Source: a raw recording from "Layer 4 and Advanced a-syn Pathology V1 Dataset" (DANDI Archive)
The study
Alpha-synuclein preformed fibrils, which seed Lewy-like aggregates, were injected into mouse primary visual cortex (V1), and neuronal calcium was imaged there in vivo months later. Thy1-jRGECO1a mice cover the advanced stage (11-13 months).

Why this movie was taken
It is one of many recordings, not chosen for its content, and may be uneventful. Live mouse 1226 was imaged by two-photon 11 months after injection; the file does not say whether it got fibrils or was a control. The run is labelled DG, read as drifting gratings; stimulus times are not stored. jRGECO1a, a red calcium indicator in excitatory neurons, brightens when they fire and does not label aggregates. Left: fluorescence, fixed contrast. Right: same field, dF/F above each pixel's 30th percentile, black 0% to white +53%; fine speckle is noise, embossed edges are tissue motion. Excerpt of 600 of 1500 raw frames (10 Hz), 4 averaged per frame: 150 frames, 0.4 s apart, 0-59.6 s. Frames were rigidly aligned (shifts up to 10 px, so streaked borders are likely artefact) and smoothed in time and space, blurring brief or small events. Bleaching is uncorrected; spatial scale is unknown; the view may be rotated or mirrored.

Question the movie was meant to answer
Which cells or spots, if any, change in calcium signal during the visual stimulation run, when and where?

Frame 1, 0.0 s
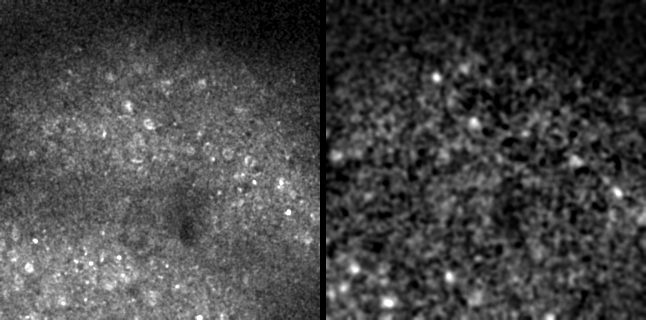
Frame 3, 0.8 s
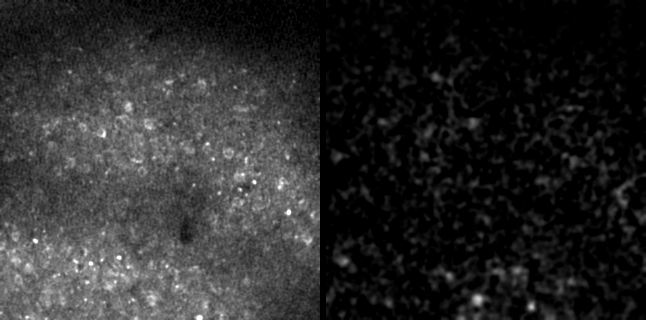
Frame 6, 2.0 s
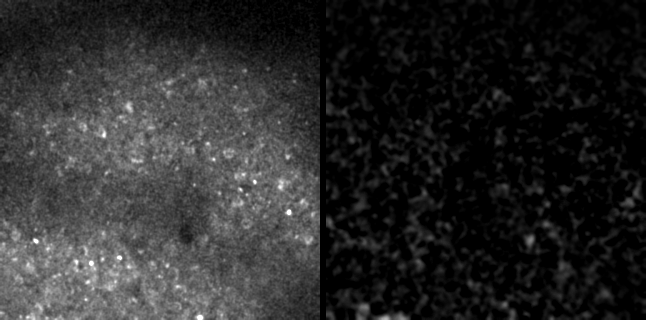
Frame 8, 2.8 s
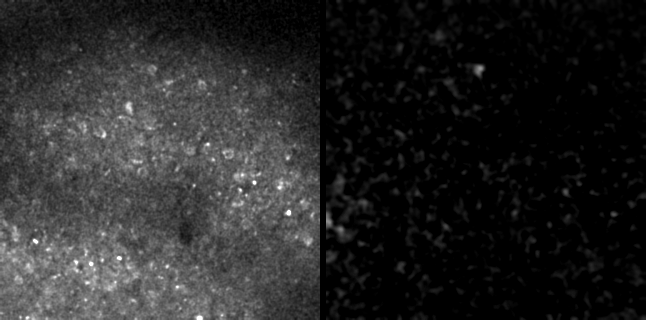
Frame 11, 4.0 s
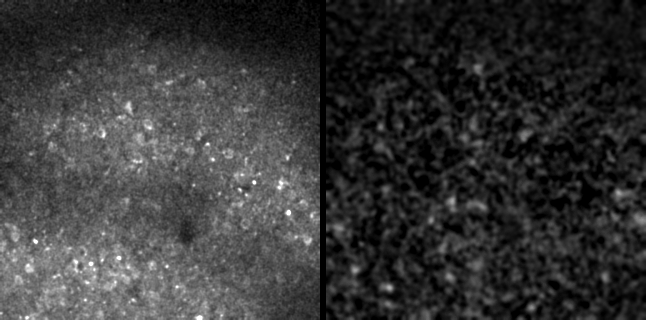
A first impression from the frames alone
Two ensembles recur in swapped positions, pointing to shuffled blocks rather than a fixed 32 s sequence. Seen in the frames: three sites below the shadow active at 0.0 s reappear together at 44.0 s, but not at 32.0 s. A different trio active at 12.0 s, two toward the lower left and one weaker toward the lower right, reappears at 32.0 s, but not clearly at 44.0 s. A fixed eight-cycle sequence predicts 0.0 with 32.0 s and 12.0 with 44.0 s. These pairs are crossed, while other cells do repeat at 32 s (4.8 and 36 s, 20.4 and 52.4 s, 23.6 and 55.6 s). Inference: each block of eight cycles may present the same stimuli in partly different order. That would explain the only moderate 32 s similarity in the earlier notes. Alternatives are spontaneous ensemble replay, or chance overlap after choosing times by eye. Ensemble identity would then reveal stimulus identity without a log.

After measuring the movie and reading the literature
Two cell trios recur; stimulus order stays unknown
In one patch of a mouse's visual cortex that brightens every four seconds during a visual test, two groups of three cells each fired together twice, 20 or 44 seconds apart, but this did not hold across the whole field or in other recordings and cannot reveal the order of the pictures shown.

The claim needed a log or the full recording to test stimulus order; neither is here. It also needed the trio test in the whole field and in other runs, and both came out against generality: 1 of 15 cycles in the whole field (p=0.71), 0 of 15 in another mouse and 1 of 15 (p=0.26) in a second run of this mouse.

What is seen is narrower. V1 cells prefer particular grating directions, so a returning stimulus tends to drive the same cells. This recording pulses every 4.0 s and the spontaneous run does not. Trio A fires together at 0.0 and 44 s, weakly at 4 s, and is silent at 32 s. Trio B fires together at 12 and 32 s only. In the lower field, which the reader had chosen, 5 of 15 cycles have a recurring trio, p=0.002, also with the first cycle left out, and three other phases of the cycle give 0, 0 and 1.

The trios differ in strength. The 12 and 32 s patterns are the most alike of 105 pairs across the field, also when sites are chosen without those cycles and in the fluorescence panel. The 0 and 44 s match is sixth, and 24th without its three strongest cells. A count of shared events makes neither significant after correction.

The swapped order does not establish shuffled blocks. Similarity within and between putative blocks of eight hardly differs for any block start. A fixed 32 s list is not excluded: a slight excess at 32 s appears here and in another mouse, but not in this mouse's second run or after correction. V1 responses vary from trial to trial, so a missing repeat is weak evidence. Whole patterns also recur above shuffles in the spontaneous run, though slow drift inflates this.

Processing is an unlikely cause. Rigid alignment leaves at most 0.2 px motion, and close neighbours switch oppositely. Averaging and smoothing blur events over about a second and cannot copy them 20 or 44 s later (inference). Excerpting matters more: 15 cycles give at most two repeats of eight stimuli, and the 0.0 s event is cut by the start of the clip.

The nearest paper opened, PMC8376248, already reports recurring V1 ensembles; PMC4040453 reads grating direction from V1 populations. No source paper was found. Injection status is unknown, so nothing bears on synuclein pathology.

Verdict: two trios, each with two clear joint events, in one region of one run; ordinary co-activity is likeliest, cause and stimulus order untested.

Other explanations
OTHER CAUSES OF THE RECURRENCE
1. Chance or selection by eye, in time and region: about 30% overall, higher for trio A than B. For: whole field and other runs negative; A leans on cells active in many cycles. Against: lower-field p=0.002, and 12-32 is first of 105 pairs.
2. Spontaneous ensemble replay or arousal, about 17%. For: pattern recurrence in the spontaneous run. Against: restricted to the cycle peak.
3. Motion, focus or saturation, about 3%: shifts at most 0.2 px; neighbouring sites switch oppositely.
STIMULUS ORDER, if stimulus-driven (separate question)
a. Shuffled blocks of eight (the reader's reading), cannot be ranked above other shuffles. For: 12-32 and 0-44 are off the 32 s lag. Against: within- and between-block similarity differ by at most 0.03 for any block start; 9 of the 10 best pairs cross a boundary for two starts, but 63-65% is expected and eight starts were tried.
b. Fixed 32 s list with unreliable cells, not excluded. For: slight 32 s excess with equal cell weight, main p=0.048, 16238595 p=0.006. Against: 16238630 p=0.40; corrected pooled p=0.27; no repeat at 0-32, 12-44 or 8-40 s. Opposite directions of one orientation could also match off that lag (inference).

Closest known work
Nearest: PMC8376248 (opened, passages): evoked and spontaneous ensembles recur in mouse V1 under 2 s gratings. Same: groups of V1 cells recurring. Differs: one direction, known timing, GCaMP. Left as new: only an unproved guess at one run's stimulus order.
PMC4040453 (opened, passages): eight grating directions, ten repeats; direction decoded from V1 population calcium with variable responses. Differs: decoder trained with a log, lightly anaesthetised.
PMC6181368 (opened, passages): Thy1-jRGECO1a V1 cells tuned to eight grating directions. Same indicator, line and stimulus class; no order inference.
PMC8643497 (opened, keyword passages; only references returned): fibril seeding from the striatum and cortical circuit function in vivo; not V1.
PMC11291145 (abstract opening only): motor cortex hyperexcitability after fibrils; different question.

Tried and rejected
A shared 20 s and 32 s repeat in three runs (pooled p=0.008) came from a few large cells; with equal weight z=1.6 and 2.0, corrected p=0.27.
A common stimulus order across runs: main with 16238630 r=0.38 became r=0.02 with equal weighting. Scattered low p values remained among many alignments, including against the spontaneous run, so none was kept.
The planted fixed eight-cycle sequence was found with 72-100% power, but the unplanted case was 'detected' 38% of the time, because circular shifts keep each cell's own repeats; it cannot exclude a fixed order.
Isolated low p values off the cycle peak in other runs (16238595 whole field at +2.0 s, p=0.0025; 16238630 lower field at +3.2 s, p=0.01; 16238553 lower field at +3.2 s, p=0.005) rest on 1-2 cycles among many tests. They go against reading any single such p as stimulus-driven.
Registration to other runs of mouse 1226 failed.

